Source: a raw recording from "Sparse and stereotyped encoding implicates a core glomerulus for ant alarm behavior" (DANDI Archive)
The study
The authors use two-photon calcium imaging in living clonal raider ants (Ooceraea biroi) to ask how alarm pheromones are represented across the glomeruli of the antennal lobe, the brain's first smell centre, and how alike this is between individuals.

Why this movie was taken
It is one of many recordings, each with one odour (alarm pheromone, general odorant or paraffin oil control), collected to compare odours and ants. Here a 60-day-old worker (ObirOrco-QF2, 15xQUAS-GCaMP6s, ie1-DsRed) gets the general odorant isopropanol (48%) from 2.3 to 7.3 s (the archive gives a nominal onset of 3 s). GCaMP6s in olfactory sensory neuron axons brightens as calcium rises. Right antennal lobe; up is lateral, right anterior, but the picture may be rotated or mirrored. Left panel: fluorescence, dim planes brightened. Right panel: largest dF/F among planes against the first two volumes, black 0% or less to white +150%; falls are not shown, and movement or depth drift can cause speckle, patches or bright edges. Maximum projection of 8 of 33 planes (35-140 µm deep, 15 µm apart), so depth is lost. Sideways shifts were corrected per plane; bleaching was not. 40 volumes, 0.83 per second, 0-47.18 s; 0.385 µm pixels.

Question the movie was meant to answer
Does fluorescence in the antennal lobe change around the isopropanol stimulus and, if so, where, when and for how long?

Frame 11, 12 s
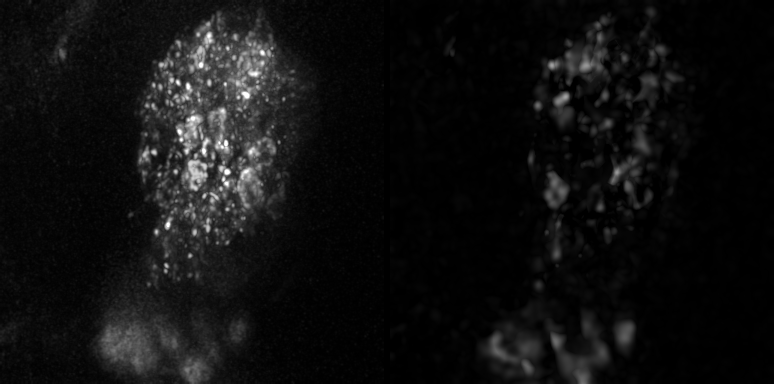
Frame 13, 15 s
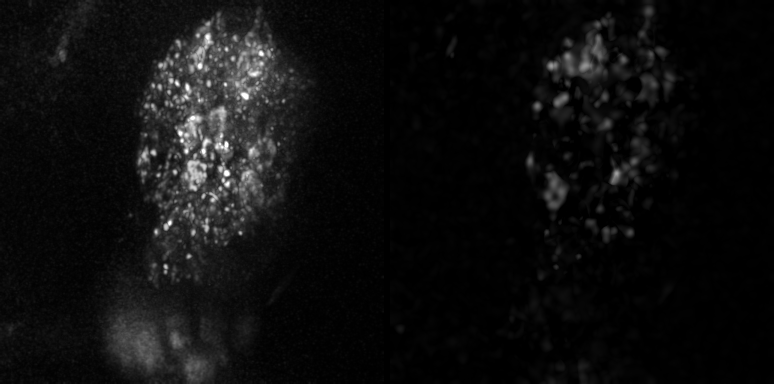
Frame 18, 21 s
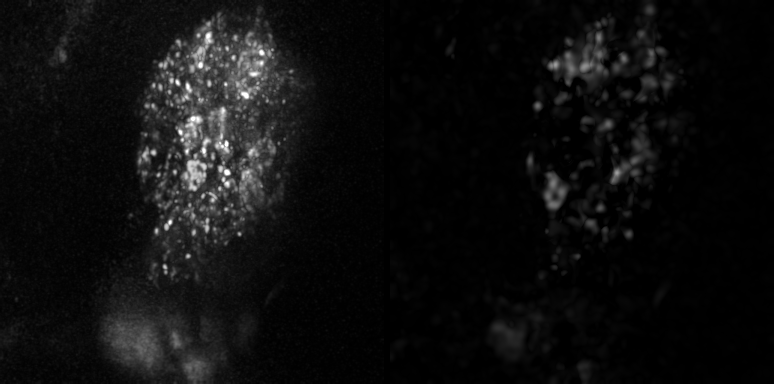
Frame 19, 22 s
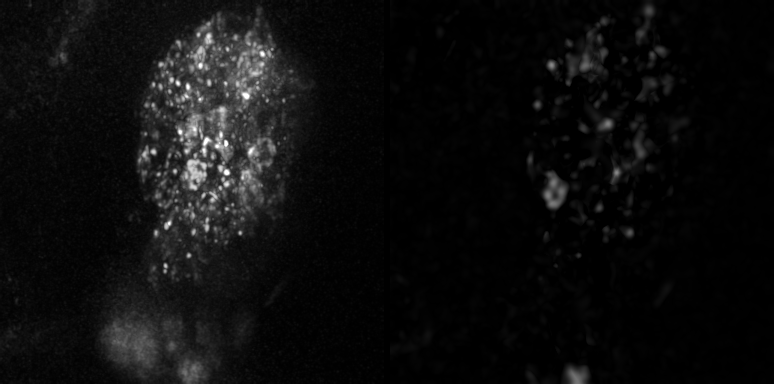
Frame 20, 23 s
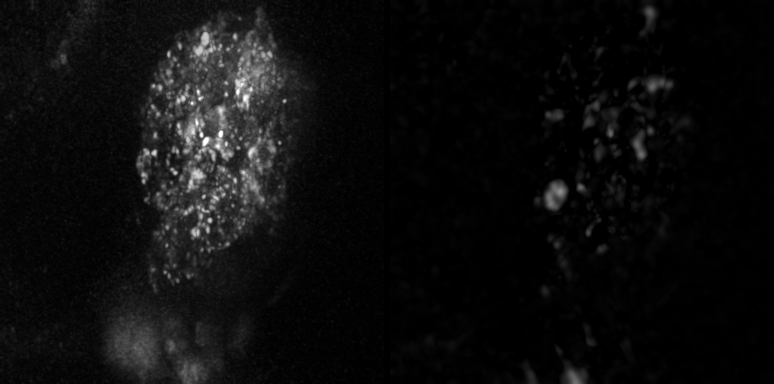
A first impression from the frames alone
One glomerulus-like unit switches on after odour offset and stays on to the end of the recording as a rim around a dark core. Seen: nothing stands out here at 10 s. By 12 s a lobed area is bright, and it lasts to 47 s, about 35 s, far longer than GCaMP6s decay after a brief event would allow. At 25-29 s, when the lobe is closest to its resting view and most speckle has gone, it is the clearest object in the map. Its core stays darker than its rim in most volumes. From about 38 s the rim is uneven, with the side away from the lateral end brightest. A pointed cap at its top is present at 12-22 s, missing at 23-27 s and back from 28 s, so the sampled cross-section changes while the signal stays. Established: in honeybees, sensory axon branches lie mainly in the outer part of a glomerulus. Inference: axons sharing one receptor may have entered a prolonged firing or raised-calcium state, through spontaneous activity, a contaminating odour, delayed receptor activation or poor calcium clearance in an old worker. The onset falls about 4 s after the nominal odour offset, so isopropanol need not be the cause. A local depth offset remains possible.

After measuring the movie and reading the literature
One smell unit lights up and stays on
In one recording from one ant given a 5-second puff of rubbing-alcohol vapour, one small unit of the brain's smell centre brightened about 11 seconds in and was still bright when filming ended 36 seconds later, but it is not known whether the vapour caused this.

In the antennal lobe, axons of smell neurons sharing a receptor gather in a glomerulus, so a patch that brightens alone may report one receptor class. What decides the cause could not be tested: no paraffin-oil trial, no full 33-plane stack and no calcium-insensitive channel were available, and the only other isopropanol trial of this ant did not show the unit (0 of 1, imperfect matching). The claim is therefore about one unit in one trial.

Seen: a patch of about 9 x 14 um is flat to frame 9, jumps at frames 10-11 (10.9-12.1 s), holds 32-44% to frame 19 and is at 59% when filming stops at 47 s. Raw fluorescence doubles while its surround dims. The onset step is the lobe's largest at that moment, 5.7 SD. A further rise near 28 s cannot be trusted: it comes as the lobe returns from a depth excursion, when other places change more.

A projection of 8 planes 15 um apart could create such a patch if tissue shifted in depth. The unit's changed texture fits that, as does a lit-up resting axon field. Three measurements speak against it. The surround is unchanged at onset (0.988, 0.988, 0.981). When the view comes closest to baseline, at frames 24-25, the unit is at 63-70%. In the excursion the patch at (70,195) disappears and this unit does not. I put a real local signal at 85%.

The 'rim around a dark core' is a hole about 3 um wide that was dim before onset too, so it need not mean activity confined to a shell.

'After odour offset' is weak, because the 2.3-7.3 s window is nominal. Local rises are slightly more numerous around frames 8-11, a pheromone unit in another ant peaks at frame 9, and the same lab measures responses at frames 9-14. That makes an odour response somewhat more likely than spontaneous or contaminant activity, about 55% given a real signal. The companion unit at (99,173) is imperfect support: it was partly up earlier and its decay overlaps the excursion.

One other unit of this ant stays bright to the end with 3-hexanone (1 of 5 other movies), but it starts during the odour and its view drifts.

Nearest in print, the same lab reports a slower decline of one glomerulus's 3-hexanone response in old ants (PMC11265976); fly sensory axons show prolonged responses (PMC5960692). Left as new is a single trial with no return to baseline in 36 s. The source paper could not be opened. Continued firing is inferred, not shown.

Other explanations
(a) Spontaneous or contaminant-driven activity of one receptor class, about 35% overall. For: no repeat in this ant (0 of 2, weak); signal about 75% of its peak after 36 s. Against: onset in the usual response window, with a small excess of other local rises. No test available.

(b) Local depth or tissue shift, about 15%. The maximum projection of 8 planes 15 um apart could in principle make a new structure appear, and the map takes the largest dF/F among planes. For: the unit's texture changes (pre/late correlation 0.39, below the 1st percentile, 0.45, of random masks); the view wanders at frames 3, 6 and 20-23; larger steps occur elsewhere at frames 18-27; at least one of the other two units with end/peak of 0.75 or more, (70,195), is depth-sensitive. Against: points 1-3 of the best explanation. Dim axons becoming bright would also change texture.

(c) Poor calcium clearance or damage in an old or heated preparation: overlaps the others as a mechanism; untested.

(d) Display, two-volume baseline, saturation or repeated frames, under 2%. 40 distinct frames; rise in both panels; unsaturated; volumes 3-9 are also low. Excerpting does cut the end, so total duration is unknown.

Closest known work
Nearest opened: PMC11265976. Same: transgenic line, age, microscope and odours; 3-hexanone responses in glomerulus PGb decline more slowly in old than young ants. Differs: averaged over ants, another odour, a named glomerulus. Left as new: one isopropanol trial in which one unit has not returned to baseline 36 s after onset.

PMC5960692 (opened): Drosophila ORN axons show on, off and prolonged calcium responses outlasting a 10 s odour. Same kind of event; differs in species and odour.

PMC6581506 (opened): fly ORN axon calcium is sustained while the odour lasts; one legend mentions slow decay outlasting the stimulus in PN measurements. Differs: mostly odour still present.

PMC2841603 (opened): Camponotus projection neurons show late maxima and prolonged tonic parts lasting seconds. Differs: second-order cells, shorter.

PMC13733831 (opened, abstract only): spontaneous calcium events in O. biroi pupal OSNs. Differs: developing animals.

PMC3226658, PMC13066794: search hits, not opened.

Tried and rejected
Same-ant registration: local match 0.72-0.78 (rec_15991110) and 0.85 (rec_15990879); the matched area reached at most about 22% without a ring, and a brief 30% at frame 8.

End/peak of 0.75 or more as a sign of persistence: rejected as undiagnostic. Among the 8 brightest units per movie it is met by 3 (main), 4 (rec_15991110, where lobe correlation drops 0.89 to 0.70), 2 (rec_15990879), 0, 0, 0. In the main movie (70,195) vanishes at frame 20 and (84,262) peaks during the excursion beside its largest step, so only the reported unit is kept.

Rim/core by mask erosion gave a brighter core because it missed the off-centre hole; replaced by a radial profile.

The late jump in rec_15991110 is not counted as a repeat. rec_15998865 and rec_15998799 are movement-dominated (correlation down to 0.48-0.62).

The second rise near 28 s was dropped as evidence.

